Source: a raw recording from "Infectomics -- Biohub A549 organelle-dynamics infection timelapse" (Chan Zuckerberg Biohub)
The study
Live A549 human lung adenocarcinoma cells carrying a fluorescent organelle reporter were filmed on Mantis, a combined label-free and light-sheet microscope, uninfected or after adding dengue or Zika virus. The collection follows organelles and cell structure over time in the three conditions.

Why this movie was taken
It is one of 12 dengue fields (MOI 5) filmed with this marker, here from well B2; it was not chosen for what it shows and may be uneventful. Top panel: SEC61B (green), marking the endoplasmic reticulum, as the archive's projection, which may not span the whole cell depth (gamma 0.7, fixed contrast; the brightest parts can saturate). Bottom panel: label-free phase of the same field, one plane. The archive lists a viral sensor (magenta), but these cells appear to lack it, so no channel shows which cells are infected. There are 50 frames, 30 min apart, from 4 h to 28.5 h after infection, taking the archive's time as the first frame; 0.170 µm per pixel. Bleaching, drift and focus are uncorrected. Fields of one well may overlap.

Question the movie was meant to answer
Do ER signal and distribution, cell shape, division or survival change over this period after dengue virus is added, and if so when and in which cells, compared with uninfected and Zika fields?

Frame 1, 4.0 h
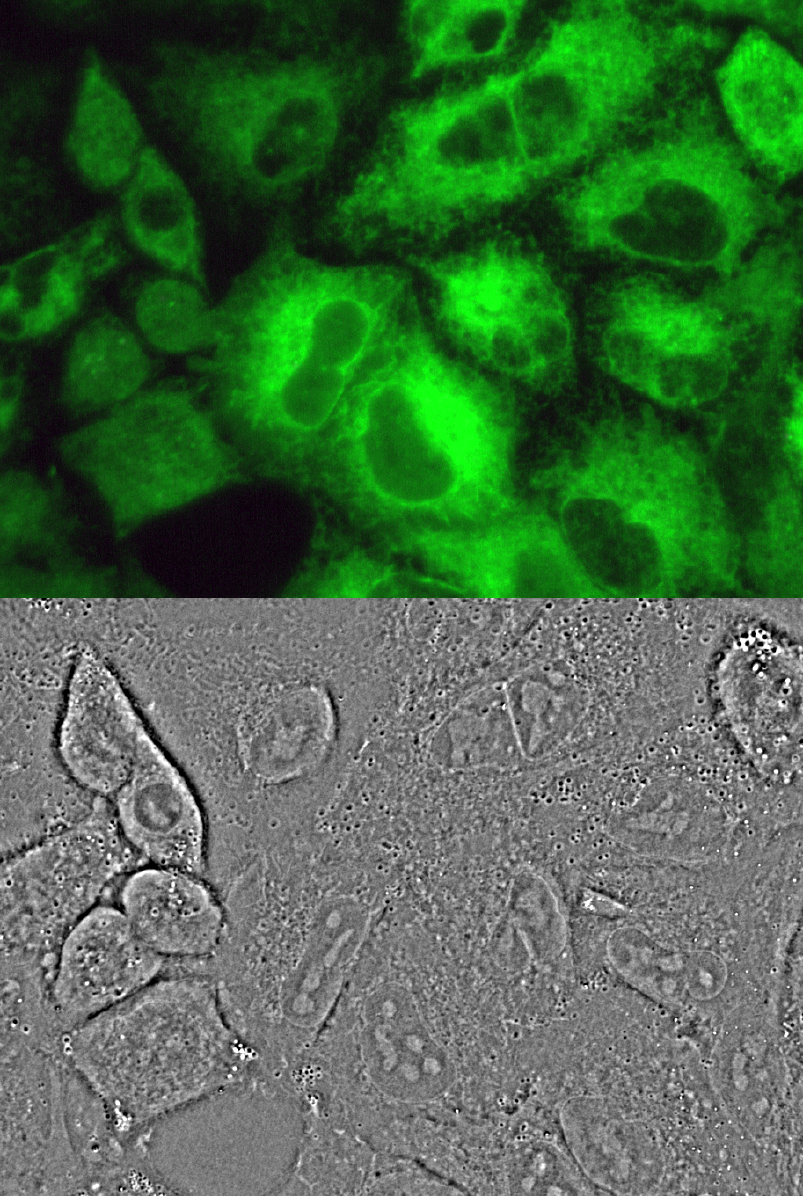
These A549 lung epithelial cells carry a reporter on SEC61B, a subunit of the ER channel that threads new proteins into or across the membrane. The ER is continuous with the nuclear envelope, so SEC61B traces both: thin rims around dark nuclei, dense perinuclear sheets, and a looser network thinning toward the cell edges.

Flaviviruses depend on this organelle. In other work, their RNA is translated at the ER as one polyprotein inserted through the SEC61 channel (reviewed for Zika, PMC6971992); dengue then folds ER membrane into replication compartments and buds new particles into the lumen. At 4 h, entry and first translation would be expected, with major ER remodelling probably still ahead.

Most cells are flat and spread, with intact nuclei and distinct nucleoli in phase. Several concentrate ER on one side of the nucleus, often where it is indented or lobed, probably around the centrosome and Golgi. Such crowding can occur without infection, so it is a baseline here. A cluster of thicker, compact cells beside a cell-free gap has dimmer, more diffuse SEC61B, perhaps from lower expression or ER outside the sharp focal depth. One large cell appears to hold two nuclei pressed together: the straight membrane line between them stops at their edges, within one shared ER mass, so it is more likely apposed nuclear envelopes, or one deep fold, than a border between cells. No cell is clearly in mitosis or dying.

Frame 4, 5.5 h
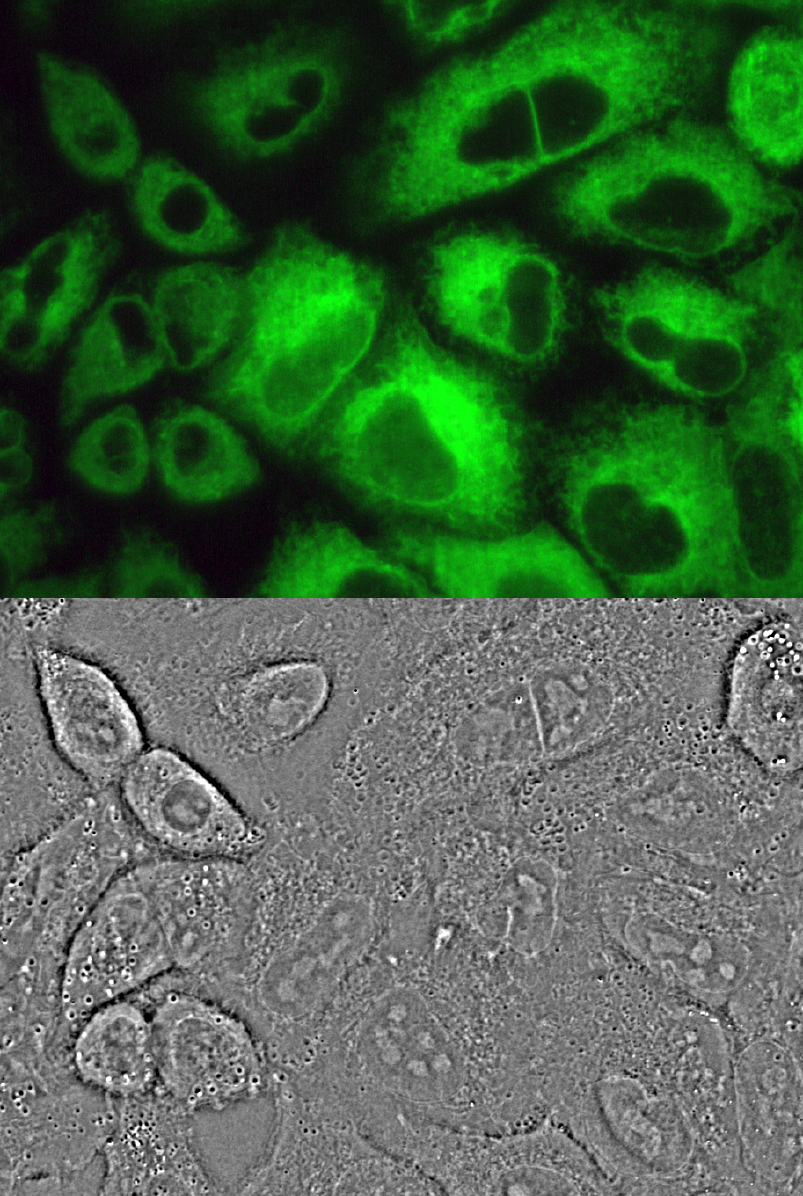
One cell in the compact cluster has divided. The squarish cell, which showed no clear nucleus at 4.0 h and may already have been entering mitosis, rounds up by 4.5 h and is two rounded daughters by 5.0 h. By 5.5 h each daughter has a dark nucleus with a SEC61B rim and is spreading again: ER membrane has rewrapped the chromosomes and the cortex is relaxing. The two rounded neighbours above also flatten and reveal nuclei, consistent with, but not proof of, an earlier division. Division therefore continues in this dengue-exposed well, though this cell's infection status is unknown.

Elsewhere, the bright juxtanuclear ER persists. The fading peripheral network and darker nuclei occur across many cells, so a focal shift probably explains them better than ER collapse.

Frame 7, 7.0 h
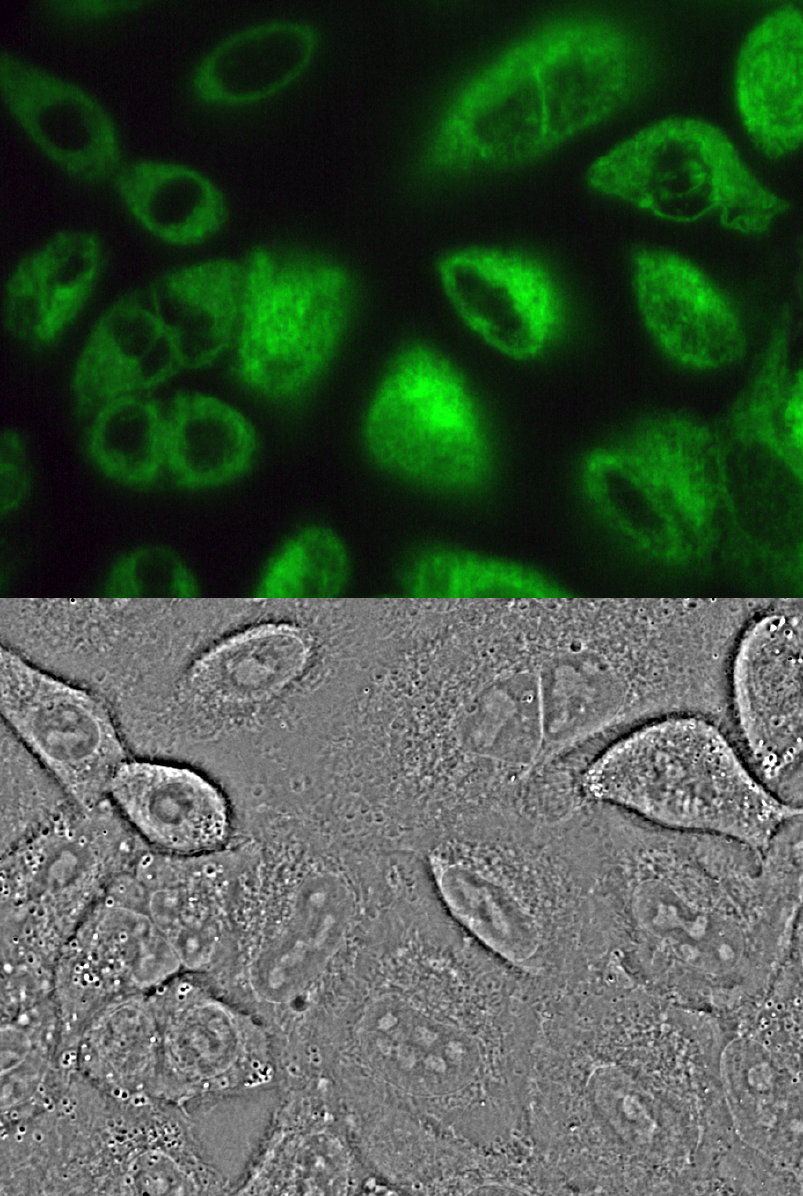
One flat cell beside the binucleate-looking cell contracts abruptly: still spread at 6.5 h, by 7.0 h it is thick and sharp-edged, with a tapered tail. SEC61B-positive membrane now loops across its nuclear area, probably because the nuclear envelope folded as the cell, and with it the nucleus, lost spread area. This could be pre-mitotic rounding, migratory detachment or early injury; whether it divides, respreads or blebs should distinguish them.

The two daughters instead continue to flatten against each other, with nucleoli now visible, as expected for early G1. The central cell with a lobed nucleus remodels more gradually, its lobes rearranging before the nucleus appears elongated and crinkled.

The other flat cells have not lost their ER. Their SEC61B area shrinks all at once at 7.0 h while phase still shows them spread, so the fluorescence plane has probably moved up toward the cell tops. No dengue-specific ER change can be read from this.

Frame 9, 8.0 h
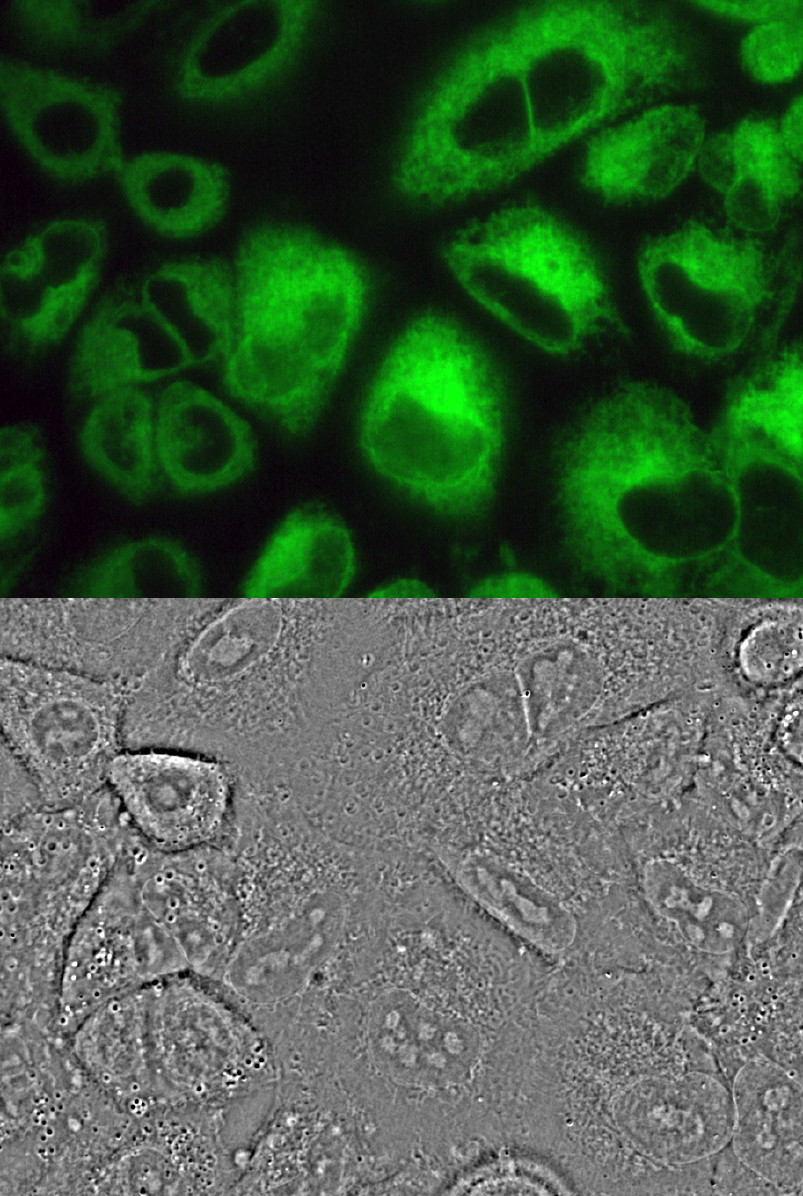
The contracted cell beside the binucleate-looking cell most likely completed division. By 7.5 h two smaller, thick cells fill its place, each with a nucleus-like clearing, and by 8.0 h the one nearer the binucleate-looking cell has flattened. That favours mitosis over injury, so the membrane loops at 7.0 h were probably nuclear-envelope or ER rearrangement during mitosis. Its partner is harder to follow: round SEC61B-rimmed bodies now lie there, perhaps nuclear lobes or blebs.

The neighbouring cell at the field edge becomes spherical by 7.5 h, then gives way to smaller thick bodies, possibly another division. A flat cell at the lower edge has also rounded by 8.0 h; its fate is open.

In the flat cells, sharp nuclear rims and lacy peripheral ER return together, supporting the focal-shift explanation. Dense ER still fills the concave side of several nuclei, as before, so no dengue-specific remodelling is evident. Two dark nuclei meeting at one line strengthen the binucleate reading.

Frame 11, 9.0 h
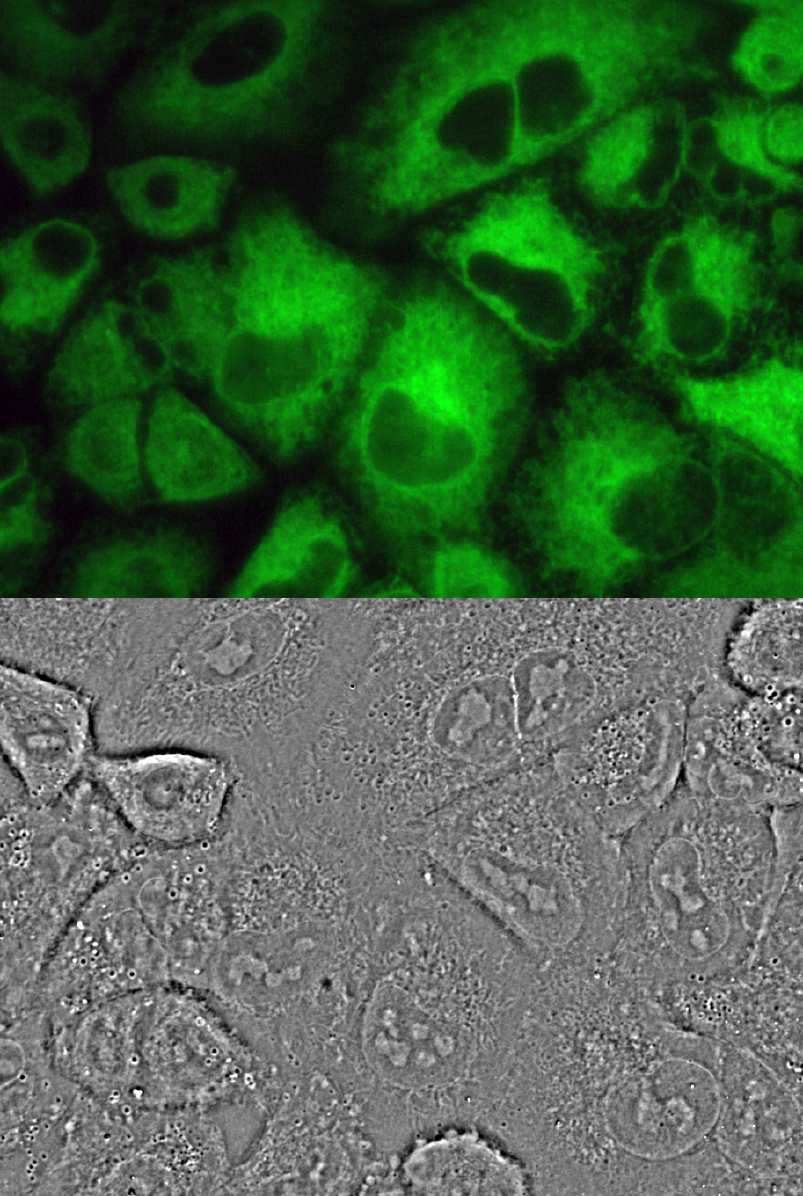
Both cells beside the binucleate-looking cell are now spreading into daughter-like neighbours, which supports the earlier division. By 9.0 h they meet along a clear border in phase, and each has dark nuclear areas with SEC61B rims. The small round bodies seen in the partner now look like lobes of one irregular nucleus rather than surface blebs. Uneven envelope reassembly after mitosis could produce this, but micronuclei from missegregated chromosomes remain possible.

In the flat cell just below them, the bean-shaped nucleus pinches sharply by 8.5 h and stays two-lobed. Phase still shows one continuous outline, and ER fills the cleft, so this is probably cytoskeletal or centrosomal indentation rather than nuclear splitting.

The cell at the opposite edge of the field retracts and thickens, through either migration or early rounding. The rounded lower-edge cell is still domed, its fate unresolved.

Peripheral ER looks broader and several nuclei hazier, most likely because focus has moved toward the cell bases. No dengue-specific ER change or clear death is visible.

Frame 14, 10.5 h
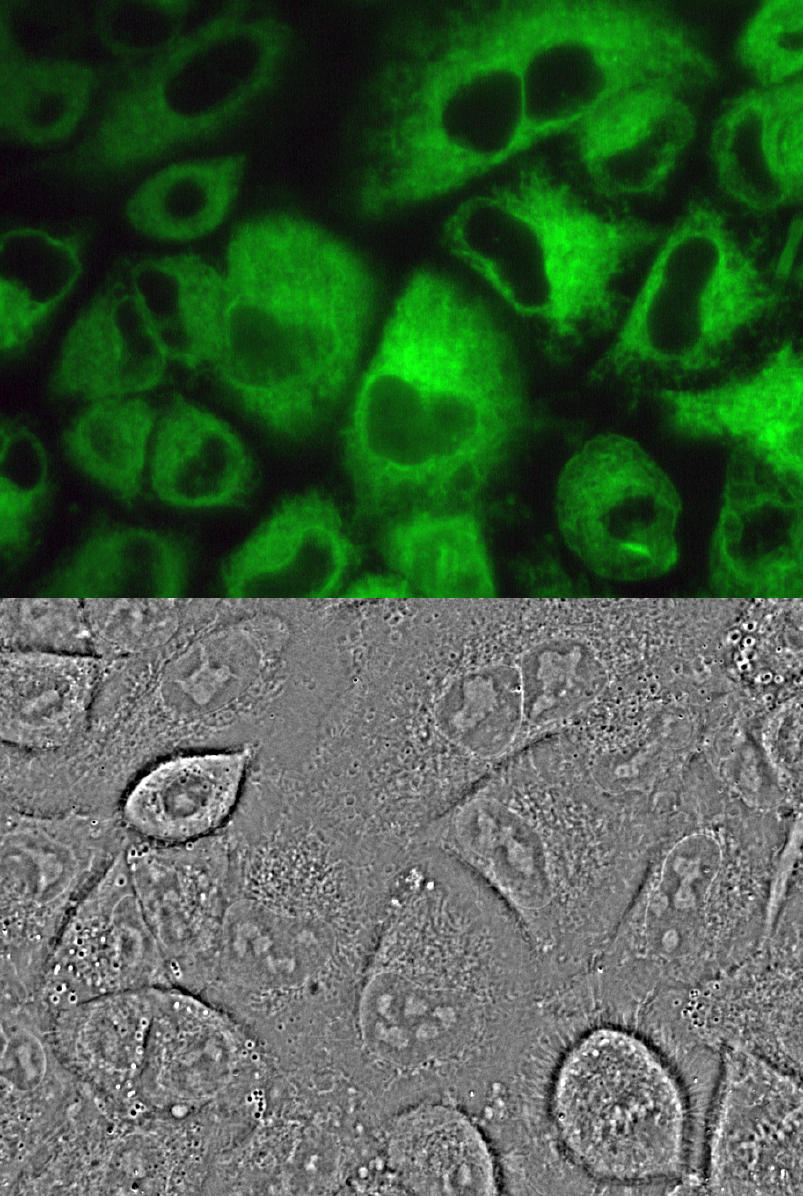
The large round-nucleus cell near the lower edge is probably entering mitosis. It is still spread with an intact nucleus at 10.0 h, but by 10.5 h it has become a thick dome, leaving radial retraction fibres on the substrate. Its nuclear outline and nucleoli give way to coarse, bar-like material in phase, perhaps condensed chromosomes. SEC61B now forms curved layers around a smaller, irregular gap, with a bright stripe at its edge, fitting mitotic ER reorganisation. Its neighbour separates from 9.5 h and also retracts, with irregular internal membranes; near-synchronous mitosis is possible, but their division or death must decide.

The previously pinched nucleus relaxes into one elongated shape as its cell lengthens, supporting reversible indentation. The lobed nucleus in the recent daughter also becomes more continuous, weakening the micronucleus idea. The domed lower-edge cell flattens by 10.0 h; whether it divided remains unclear.

Juxtanuclear ER persists elsewhere, with no identifiable dengue-specific change.

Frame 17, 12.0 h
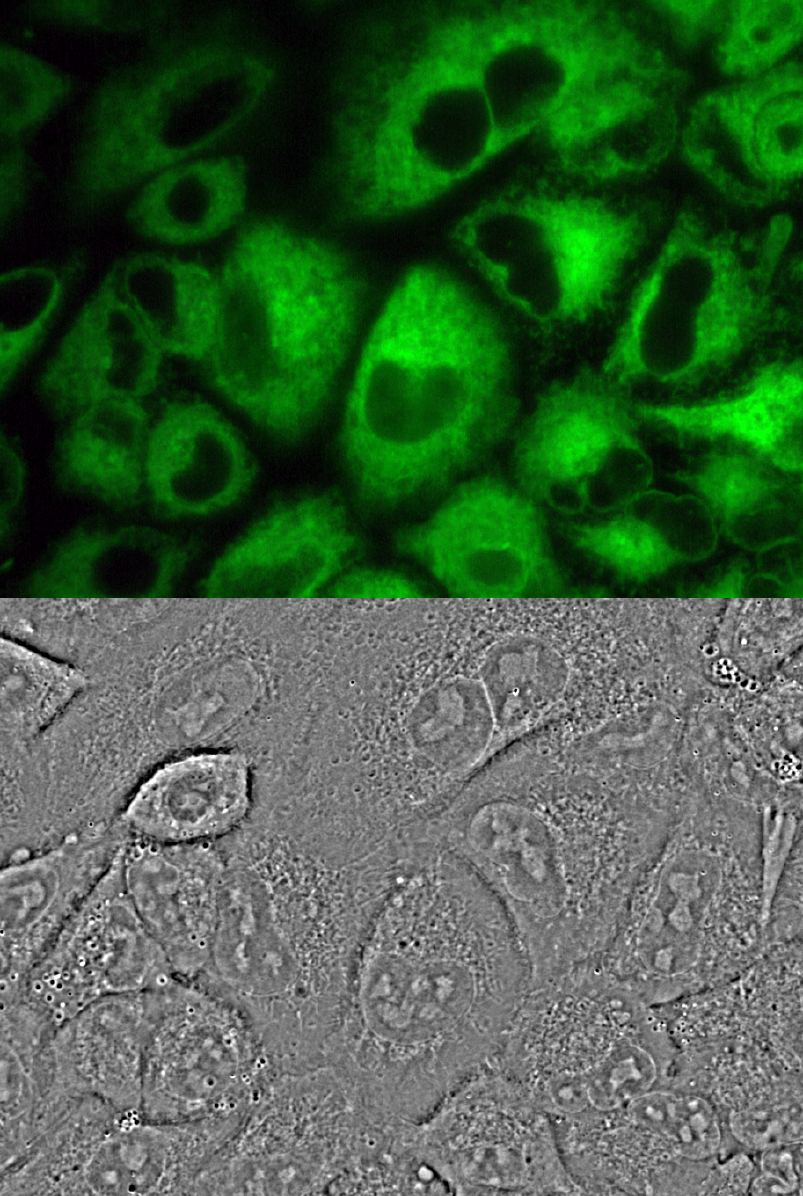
The domed lower cell has completed mitosis, so its bar-like material at 10.5 h was probably condensed chromosomes. By 11.0 h two daughters are already flattening, each with a small SEC61B-rimmed nuclear region. By 11.5 h these nuclei have swollen and lie close together across the new border, and by 12.0 h they contain clear nucleoli. The resealed envelopes are probably importing protein and expanding as chromatin decondenses. Dense ER collects on the side of each nucleus away from its sister, perhaps around the centrosome inherited from that spindle pole.

The upper daughter also has a small rimmed compartment beside its main nucleus, containing nucleolus-like material in phase. It could be a joined lobe or a micronucleus from missegregated chromosomes.

The retracted neighbour likewise respreads with rimmed nuclear areas, so it probably divided too, though the field edge hides part of it.

Juxtanuclear ER elsewhere matches baseline. There is no clear death or dengue-specific remodelling, and these divisions do not reveal infection status.

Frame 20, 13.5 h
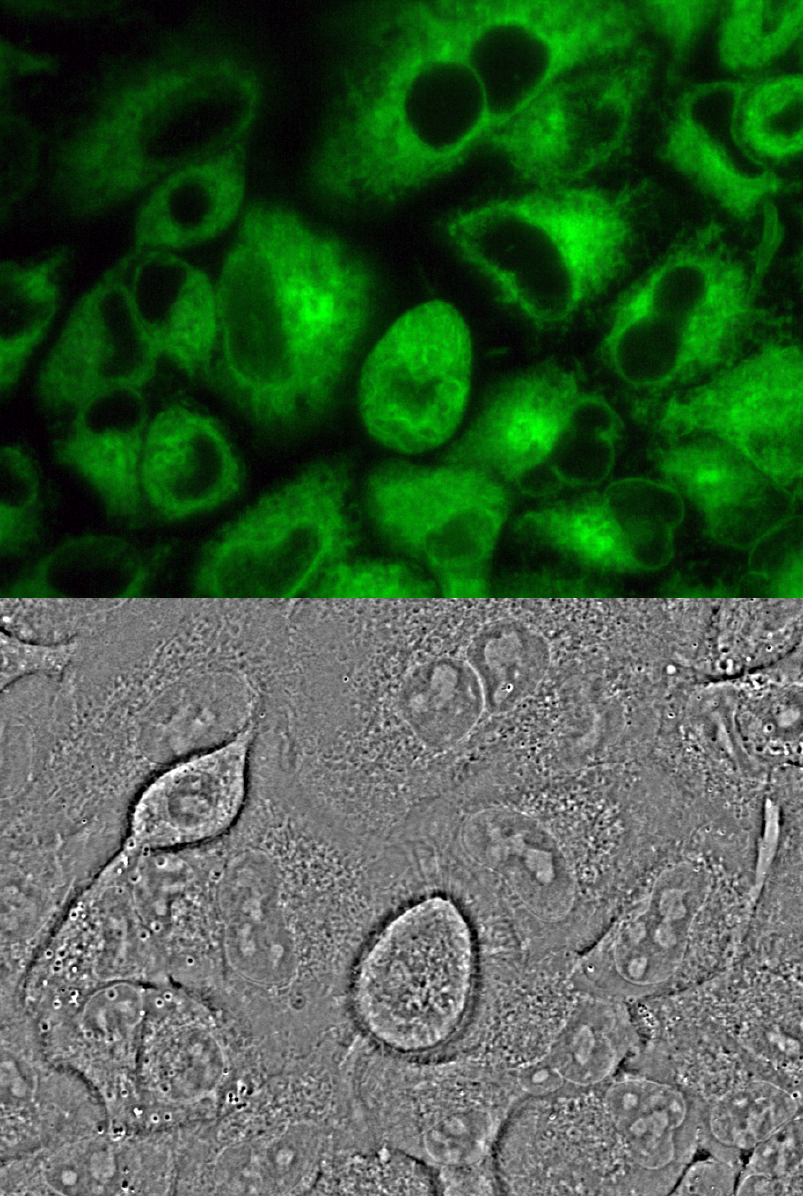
The central cell has probably entered mitosis. At 13.0 h it is still spread, with an intact nucleus and ER filling the nuclear notch. By 13.5 h it is a thick, smooth-edged dome surrounded by fine retraction fibres. Its nuclear outline and nucleoli are gone in phase, and SEC61B forms curved layers around a small, irregular gap instead of a smooth rim. This suggests that the nuclear envelope has broken down and merged into the ER, which is being excluded from the chromosomes. The earlier domed cell looked similar before dividing, but only daughters will confirm this.

The two flat cells beside it reshape their nuclei in opposite directions: one deep notch smooths out while the other nucleus narrows at its waist. Shifting cytoskeletal forces are a likely cause.

In the recent upper daughter, the main nucleus becomes more folded and the small rimmed compartment persists, keeping a micronucleus possible. The ER haze at 12.5 h is defocus. No dengue-specific remodelling or clear death is visible.

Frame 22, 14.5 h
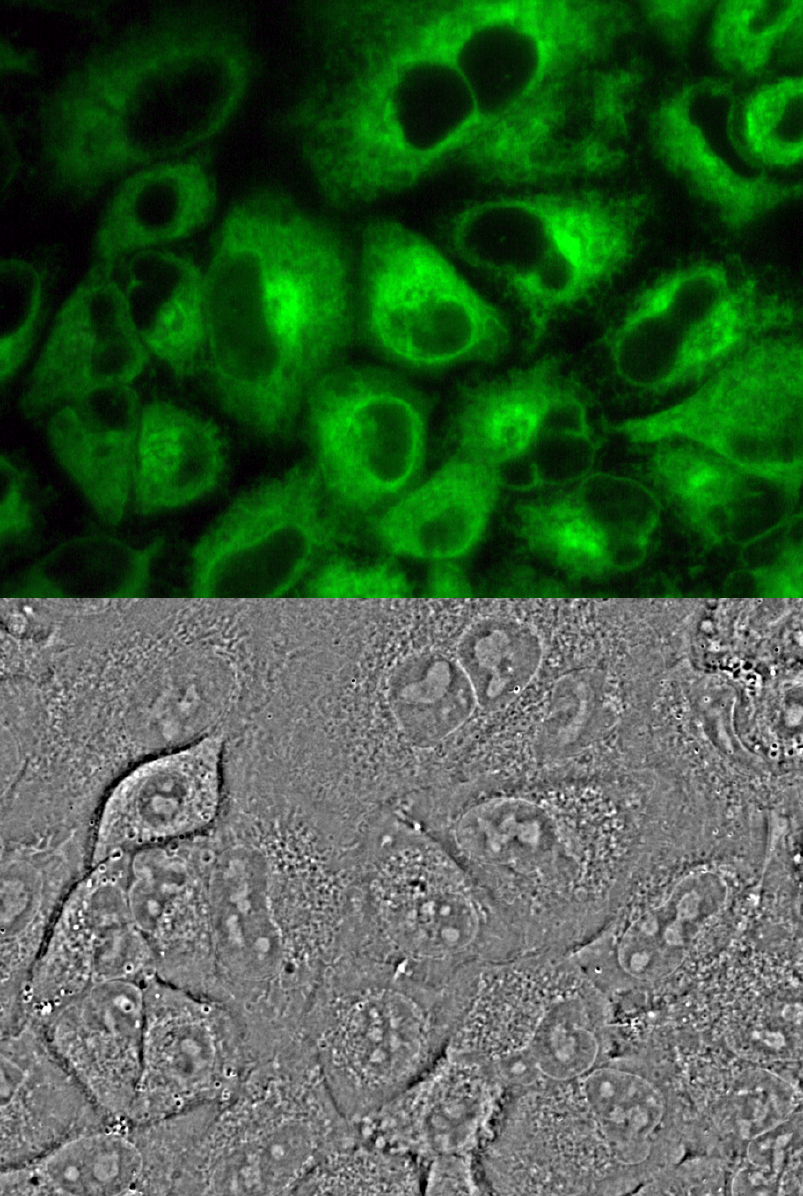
The central dome has divided, confirming that it was in mitosis at 13.5 h. By 14.0 h it is two thick daughters, each with a small, flattened nucleus already rimmed by SEC61B, so chromosome separation, cleavage and most envelope resealing fit within about 30 min. The upper nucleus still has ER fingers indenting the side away from its sister. By 14.5 h both nuclei have swollen, nucleoli have reappeared in phase and the daughters have flattened, consistent with early G1. Denser ER again lies on the side away from the sister, as in the earlier pair, fitting a centrosome-based arrangement.

The notch that had smoothed in the flat cell above returns at 14.0 h with ER wedged into it, while its neighbour's narrow waist widens, supporting reversible deformation.

Below the lower daughter, another cell narrows and by 14.5 h has a thick, ruffled or blebbing edge. Retraction, early mitosis or injury remain possible. No dengue-specific ER change is evident.

